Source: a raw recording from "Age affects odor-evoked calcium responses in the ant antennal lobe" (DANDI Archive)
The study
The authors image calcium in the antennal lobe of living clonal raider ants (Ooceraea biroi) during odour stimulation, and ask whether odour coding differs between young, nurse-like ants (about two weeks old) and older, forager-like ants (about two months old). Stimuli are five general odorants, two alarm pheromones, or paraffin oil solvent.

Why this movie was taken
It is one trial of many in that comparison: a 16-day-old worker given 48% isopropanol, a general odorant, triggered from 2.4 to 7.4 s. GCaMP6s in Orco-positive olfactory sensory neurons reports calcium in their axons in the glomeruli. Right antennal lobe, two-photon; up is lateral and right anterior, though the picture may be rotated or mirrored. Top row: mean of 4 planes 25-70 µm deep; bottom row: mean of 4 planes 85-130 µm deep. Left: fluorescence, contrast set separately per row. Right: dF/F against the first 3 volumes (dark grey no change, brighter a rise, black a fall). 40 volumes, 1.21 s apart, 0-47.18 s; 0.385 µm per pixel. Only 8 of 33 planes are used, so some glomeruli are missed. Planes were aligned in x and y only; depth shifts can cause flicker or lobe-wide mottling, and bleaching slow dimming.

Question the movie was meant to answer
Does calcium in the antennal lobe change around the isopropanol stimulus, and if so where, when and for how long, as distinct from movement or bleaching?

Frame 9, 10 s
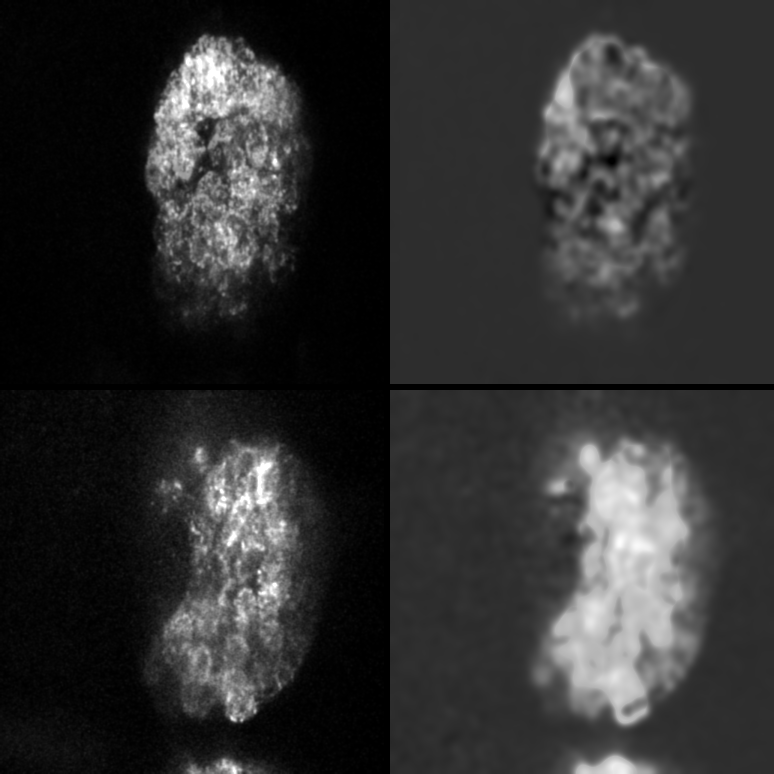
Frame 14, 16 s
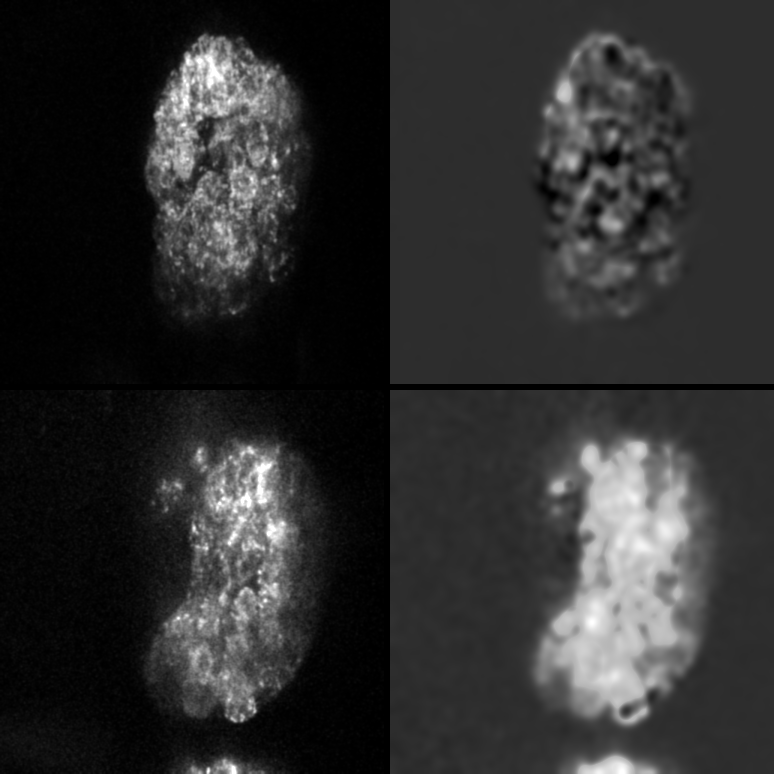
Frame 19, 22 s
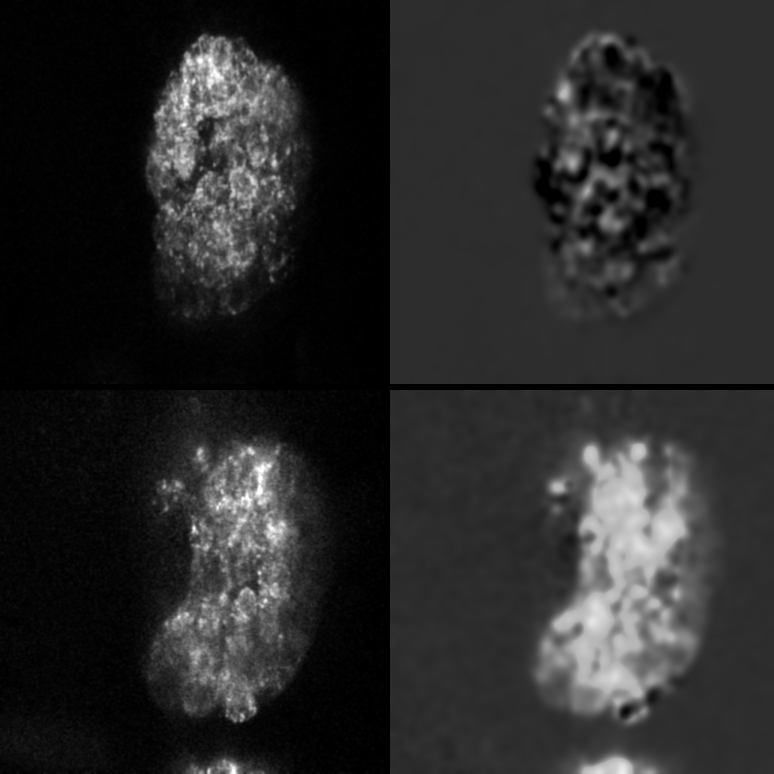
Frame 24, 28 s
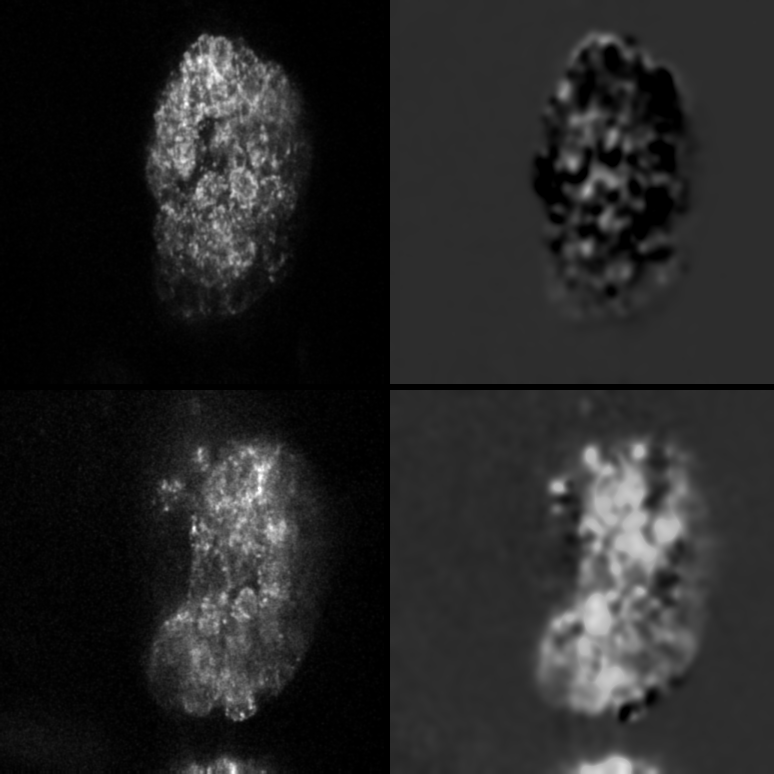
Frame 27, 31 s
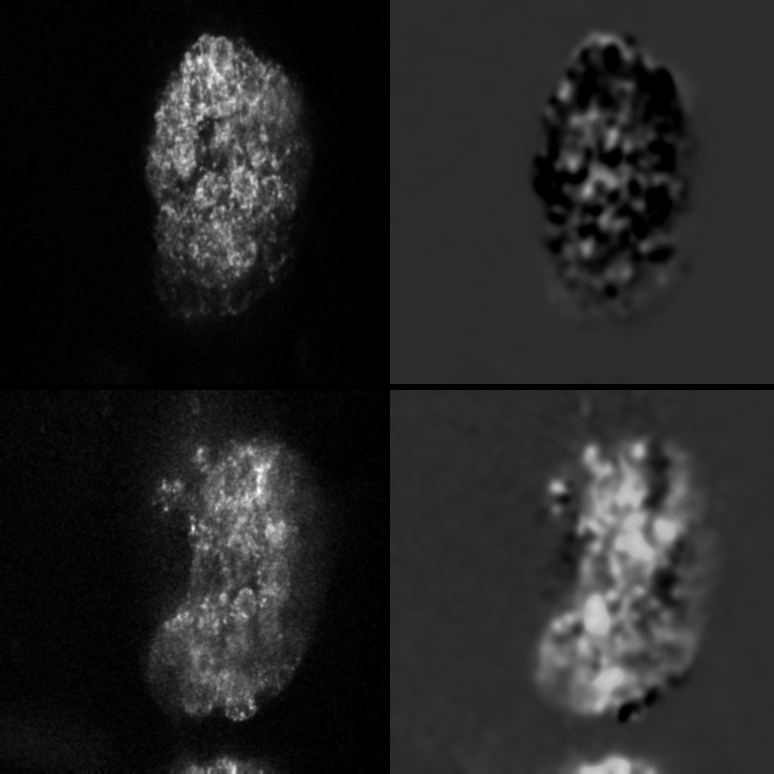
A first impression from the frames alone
Deep sensory terminals hold a plateau after odour-off and take tens of seconds to recover. Frames: deep dF/F keeps rising after the trigger ends at 7.4 s, stays high to about 16 s, then breaks up slowly into islands, some still raised at 47 s. The earlier measurements put the deep mean about 8% above baseline at the end, whereas a solvent trial in the same ant ended 11-16% below. Known: GCaMP6s usually decays within a few seconds once firing stops, so sensor kinetics alone do not explain this. Inference: concentrated alcohol may linger at the antenna, receptor neurons may fire on, or terminals may clear calcium slowly. Part of the late signal may come from depth offset, so persistence is firmer than its exact duration.

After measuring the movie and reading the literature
Isopropanol response outlasts the odour by tens of seconds
In all four trials examined, from three young clonal raider ants, calcium in deep smell-nerve endings took 15 to 20 seconds after a five-second puff of concentrated isopropanol to fall by half, but whether the odour itself lingered was not measured.

The first reader saw deep antennal-lobe terminals stay bright after a 5 s isopropanol trigger and fade over tens of seconds. The measurement bears this out. The deep mean starts to rise at 4.8 s, nearly doubles by 8.5 s, holds to about 16 s, passes half at 27.8 s and is 5-8% above baseline at the end. Slow recovery appears in 4 of 4 isopropanol trials from three young ants, with half-fall at 23.0-27.8 s, and in 0 of 2 contrast trials (solvent in the same ant, 3% propionic acid in another). The long plateau is less general: the same ant's repeat trial leaves it by 10.9 s.

The obvious artefacts do not explain it. Sideways motion is about a pixel. The brain drifts in depth, but it drifts in the solvent trial too, and fluorescence there only falls. In 3 of 4 trials the view returns close to its starting depth late on, and the deep level is still 22-35% up at 31-39 s; the repeat trial offers no such frames. Plane averaging mixes glomeruli, but identical processing of solvent gives no rise, and a local-contrast measure that ignores diffuse scatter shows the same slow course in 4 of 4. The islands at 40-47 s are not secure: their map matches poorly between two trials of one ant, and the last tail depends on bleaching correction.

Why it lasts is untested. No odour trace at the antenna was found in the Methods read, and firing was not recorded. GCaMP6s usually decays within seconds (established knowledge), so either neurons keep being driven or calcium clears slowly. My best reading, inferred, is continued drive at a very high dose from leftover isopropanol, slow receptor shut-off, or both. I looked for deep terminals recovering more slowly than equally strong shallow ones, which would argue against a simple vapour tail. After bleach correction this is clear in 2 of 4 trials, depends on the reference in one, and is absent in ant C. It does not decide the matter.

The source paper already reports that concentrated isopropanol often activates much of the lobe in young ants, and measures its 'peak' in volumes 9-14, after the odour is off. Figure 4 is said to plot focal-glomerulus time courses, so slow decay may be visible there, but the text does not mention it. The nearest opened result is prolonged receptor-axon calcium in flies; minutes-long receptor firing is also known there. What is left is a repeatable ant example, broad within the deep lobe, at a very high dose. It would gain interest only if an antennal odour measurement showed a clean offset.

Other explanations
1. Slow calcium clearance or store release in terminals, or indicator saturation or buffering, without continued firing: about 20%. For: fly ORN terminals have a delayed store-dependent component after 5 s odour (PMC3226658). Against: lobe-average dF/F of about 0.7-1.4 and highest patch 3.2 lie below the indicator's full range (established knowledge), though single terminals blurred into these averages could saturate.
2. Circuit effects at the terminals (presynaptic facilitation, coupling of co-housed neurons): about 10%; untested.
3. Non-specific effect of concentrated alcohol vapour on antennal neurons: about 7%. For: very broad activation. Against: the paper reports a >57-fold lower mean peak in old ants.
4. Depth shift, bleaching or display artefact as main cause: under 3% for persistence to about 33 s; about 50% for the islands and the last few per cent at 40-47 s.

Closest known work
PMC5960692 (opened), nearest: fly ORN axon terminals show 'prolonged' calcium outlasting 10 s odours including 1-propanol and 1-butanol, with clean PID-checked pulses; but at low dose, most positive responses are back to baseline within a 20 s recording, and the pattern changes at offset. Left as new: an ant example, most of the deep lobe, half-fall 15-20 s after odour-off, at a far higher dose and without an odour check.
PMC11265976 (source, opened): same experiment; reports breadth and size, measures the peak after odour-off, does not discuss isopropanol persistence.
PMC4735300 (opened): fly Or42b neuron fires for minutes after 0.5 s of particular odorants through slow receptor termination; ligand- and receptor-specific, not lobe-wide. Cites Montague et al. 2011 on supersustained responses (PMC3116233, not openable).
PMC3226658 (opened): fly ORN terminals, store-dependent second calcium component with 5 s odours and a short tail.
PMC2841603 (opened): carpenter ant, slow return over several seconds after 1 s aliphatic odours, some prolonged tonic; second-order neurons.
PMC12758820 (opened): delivery tails after valve closure seen for the least volatile compounds, partly a PID artefact; isopropanol is volatile (established knowledge), so a long tail is not automatic.
PMC10334690 (Hart 2023, same method): not openable.

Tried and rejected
Depth drift as cause: rejected to about 33 s in 3 of 4 trials; the repeat trial has no depth-restored late frames. x-y motion, saturation: small. Diffuse scatter as the source of the slow course: local-contrast measure shows the same course in 4 of 4.
General shallow/deep difference: first seen in size-matched patches without bleach correction, but there already contradicted in places: ant C 0.2-0.4 bin (shallow 0.52, deep 0.36 at 15 s) and ant B 0.6-0.9 bin (shallow 0.56, deep 0.49 at 25 s). After bleach correction, fraction kept at 18-22 s relative to 7-12 s, bin 0.25-0.5, propionic-acid reference: main 0.51 shallow vs 0.97 deep; repeat 0.66 vs 0.73; B 0.72 vs 1.35 (5 patches); C 0.65 vs 0.56, the reverse. Patches are not independent and deep ones are few. Claim narrowed to 2 of 4.
Stable late islands: not supported. The tail at 45-47 s depends on correction: raw +6 to +9% in 4 of 4, solvent-divided +29 to +33%, propionic-acid-divided +11 to +14% in the three trials printed; both references come from single trials.
Processing: the pictures average 4 planes 15 um apart and use 8 of 33 planes; this mixes glomeruli, adds depth sensitivity and cannot give single-glomerulus decay times. It did not create the persistence, since identically processed solvent shows none. The dF/F panel was not used for the numbers.

